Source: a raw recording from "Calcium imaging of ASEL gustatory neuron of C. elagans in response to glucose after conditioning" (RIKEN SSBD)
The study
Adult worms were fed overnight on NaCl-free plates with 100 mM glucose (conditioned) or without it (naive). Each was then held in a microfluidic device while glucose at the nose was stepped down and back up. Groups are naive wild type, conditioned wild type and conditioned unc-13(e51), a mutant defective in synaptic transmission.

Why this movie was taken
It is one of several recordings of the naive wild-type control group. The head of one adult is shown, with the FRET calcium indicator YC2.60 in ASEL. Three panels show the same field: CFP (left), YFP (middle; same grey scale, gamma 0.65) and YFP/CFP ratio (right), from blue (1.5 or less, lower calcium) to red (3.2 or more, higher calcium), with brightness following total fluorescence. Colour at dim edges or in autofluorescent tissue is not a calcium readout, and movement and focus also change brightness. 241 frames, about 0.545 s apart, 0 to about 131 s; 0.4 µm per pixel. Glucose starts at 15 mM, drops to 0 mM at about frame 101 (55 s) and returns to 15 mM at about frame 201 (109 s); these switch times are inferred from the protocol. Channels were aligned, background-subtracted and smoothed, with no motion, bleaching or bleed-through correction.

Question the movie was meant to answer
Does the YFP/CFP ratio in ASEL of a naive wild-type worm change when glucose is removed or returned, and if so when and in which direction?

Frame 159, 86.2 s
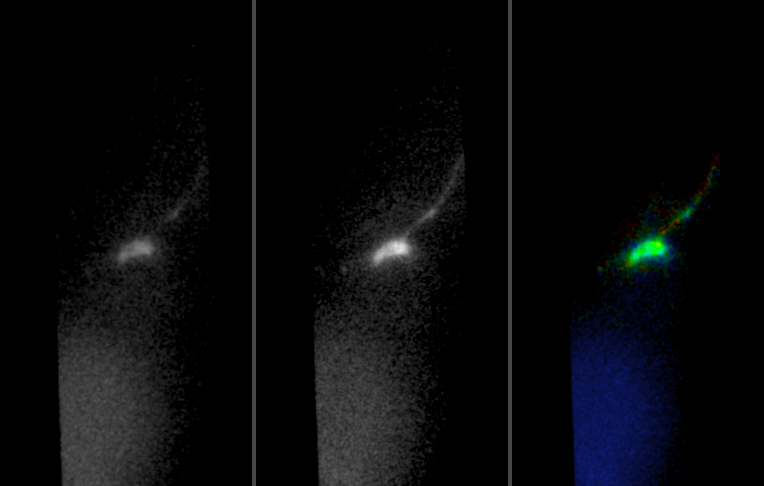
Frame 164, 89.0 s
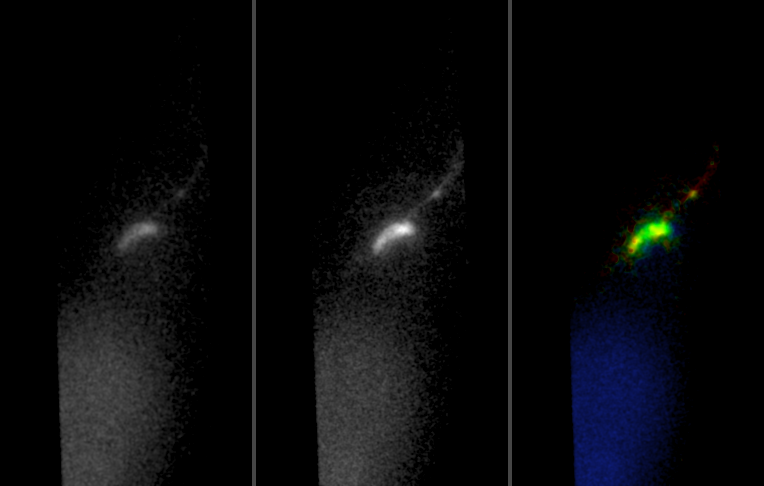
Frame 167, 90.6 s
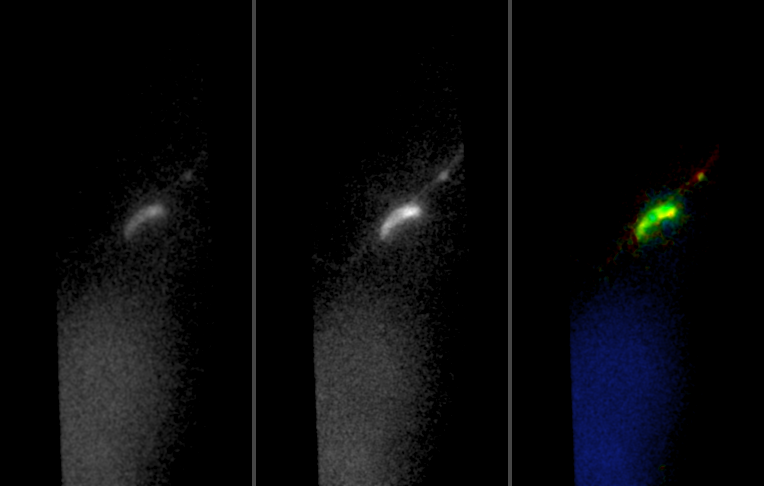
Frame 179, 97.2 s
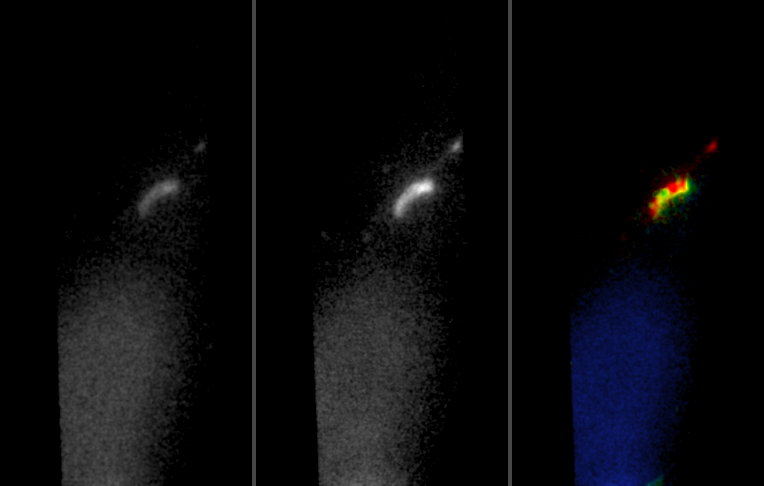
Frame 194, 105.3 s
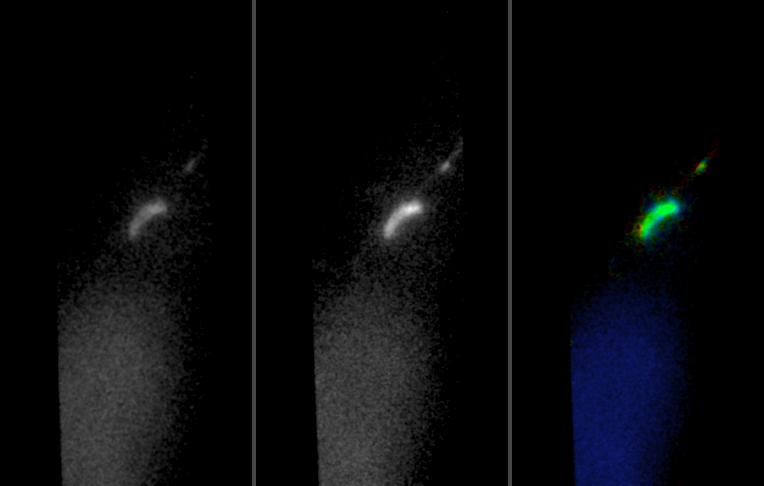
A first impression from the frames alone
The large rise late in the glucose-free period may be a delayed second phase of the removal response. Seen: with no step scheduled, calcium climbs from 88.4 s, about 33 s after removal, peaks at 98-100 s and collapses by 105 s. The notes treat this as unscheduled activity, yet they also record rises starting around 93 and 95 s in two other naive worms. Three of four naive worms starting within about 7 s could be clustering rather than chance. Inference: a rebound, a recurrent network loop or a slow intrinsic cycle could follow removal. The large peaks in this worm, near 6, 57 and 98 s, are irregularly spaced but would also allow a slow oscillator reset by the step. The other unscheduled rises come at scattered times, so the sample is too small to decide.

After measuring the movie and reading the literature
Late calcium surge is real; its cause undecided
In one unconditioned worm a taste neuron's calcium surges again about 33 seconds after sugar is removed, and two of three other such worms also rise late, but unscheduled rises occur with sugar constant too, so four worms cannot show that the late surge belongs to the removal response.

What is missing comes first: there is no recording without a glucose step, and only four naive worms are available. Whether the late rise belongs to the removal response therefore cannot be settled here.

ASEL is a taste neuron that becomes active when glucose falls. In naive_9 the YFP/CFP ratio jumps from 1.84 to 2.93 within 3 s of the inferred removal at 54.5 s, then decays. A second rise begins at 87.7 s, climbs in steps, peaks near 99 s at about 3.35 and has mostly gone by 105 s. Soma and dendrite both show it, local background subtraction keeps it, and the gut does not share it. Two cautions: CFP falls 27% while YFP gains only 2%, unlike the removal response (-19%, +20%), and the cell body moves a long way and back meanwhile. Similar positions before removal gave ratios of only 2.1-2.4, so position alone does not produce it, but dimming may enlarge it.

Two of the three other naive worms also rise late, at 95.4 s and, weakly, 92.3 s; naive_6 does not. Neither of two conditioned worms has a separate large late rise, though a high plateau could hide one. Against a special late phase, unscheduled rises also occur with glucose constant, at equal rates: 1.29 per min per worm at 15-50 s and 1.28 at 62-109 s. They decay alike. For it, rises during 0 mM bunch late: none at 62-85 s and four at 85-100 s, two of them steps of one rise. Whether that bunching beats chance depends on the detector: p=0.14 and 0.46 with one, 0.035-0.19 with another, and no three-worm cluster at stricter thresholds. The window was also chosen after seeing the data. The same three worms rise together at 2-9 s, but recording onset may trigger that, so it is weak evidence for chance.

I commit, at about 65%, to an unscheduled transient, perhaps movement-linked in this animal. Movement is not a general trigger: motion at the late onsets ranks at the 81st, 66th and 3rd percentile in the three worms. A true delayed phase stays at about 15%. Mechanism is untested.

The likely source, PMC10503759, reports the removal response and period averages; the passages read mention no second rise. Its mean of 14 naive worms and raw-data table could decide, but were not available. What is left as new is modest: 3 of 4 naive ASEL recordings contain unscheduled rises that enter the period averages.

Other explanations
1. Delayed second phase or rebound after removal (about 15%). For: 3 of 4 naive onsets lie 33-41 s after removal; late bunching above; 4-worm mean R/R0 goes 0.94 at 87 s to 1.22 at 98 s. Against: significance depends on detector and threshold; absent in naive_6, small in naive_13; shapes differ (11 s stepwise climb, 2 s spike, 3 s bump).
2. Movement-linked exposure or activity as main cause (about 12%). For: r about 0.8 with displacement in naive_9; ratio peaks at the furthest excursion; WT_5 r=0.57 in frames 116-200. Against: excursions at 35-50 s in glucose left the ratio at 2.1-2.4; naive_6, naive_8, naive_13 show no such correlation in that window; motion at the late onsets ranks at the 81st, 66th and 3rd percentile in naive_9, naive_8, naive_13.
3. Optical motion, focus or background artefact as the whole effect (about 5%). For: nearly pure CFP loss during movement. Against: matched positions, dendrite, ring, disc, gut.
4. Slow oscillator reset by the step (<5%). naive_9 onsets are 30, 22, 33, 34 s apart; naive_8 20, 26, 41, 18 s; naive_6 silent.
5. Early glucose return cutting the peak short: naive_9 falls from 99 s, unc-13_10 from about 103 s, naive_6 and WT_5 at 109-110 s. Flow timing not measured; could explain the collapse, not the rise.

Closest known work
Nearest: PMC10503759 (opened, read in part). Same: neuron, sensor, glucose step, groups, removal response. Differs: no second rise or single-worm unscheduled transients described in the passages read. Left as new: only the description of those rises in 3 of 4 naive recordings. PMC6401061 (opened, passages): all-or-none EGL-19-dependent depolarisation of ASEL to NaCl; a possible basis for abrupt rises, but stimulus-evoked and electrical. PMC8429449 (opened, passages): ASEL calcium to NaCl with adaptation; different stimulus. PMC8139836 (abstract only): motor feedback to AIY; same idea as the movement rival, different cell. No report of a delayed second ASEL response to sugar removal found in 9 searches of open titles and abstracts.

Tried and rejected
Optical artefact as the whole effect: disfavoured, though nearly pure CFP loss remains a warning. Clustering test: mixed, p 0.035-0.46 by detector, and no 3-worm cluster at strict thresholds. Early cluster as a random comparison: weakened, as recording onset may trigger it. Distinct kinetics: not found. Regular oscillator: irregular across worms. Movement as a general trigger: not supported across 3 worms. Fixed gut window (0.93 to 1.08) replaced by a tracked one because tissue moved through it. Circular-shift p-values for movement are rough because traces are slow.

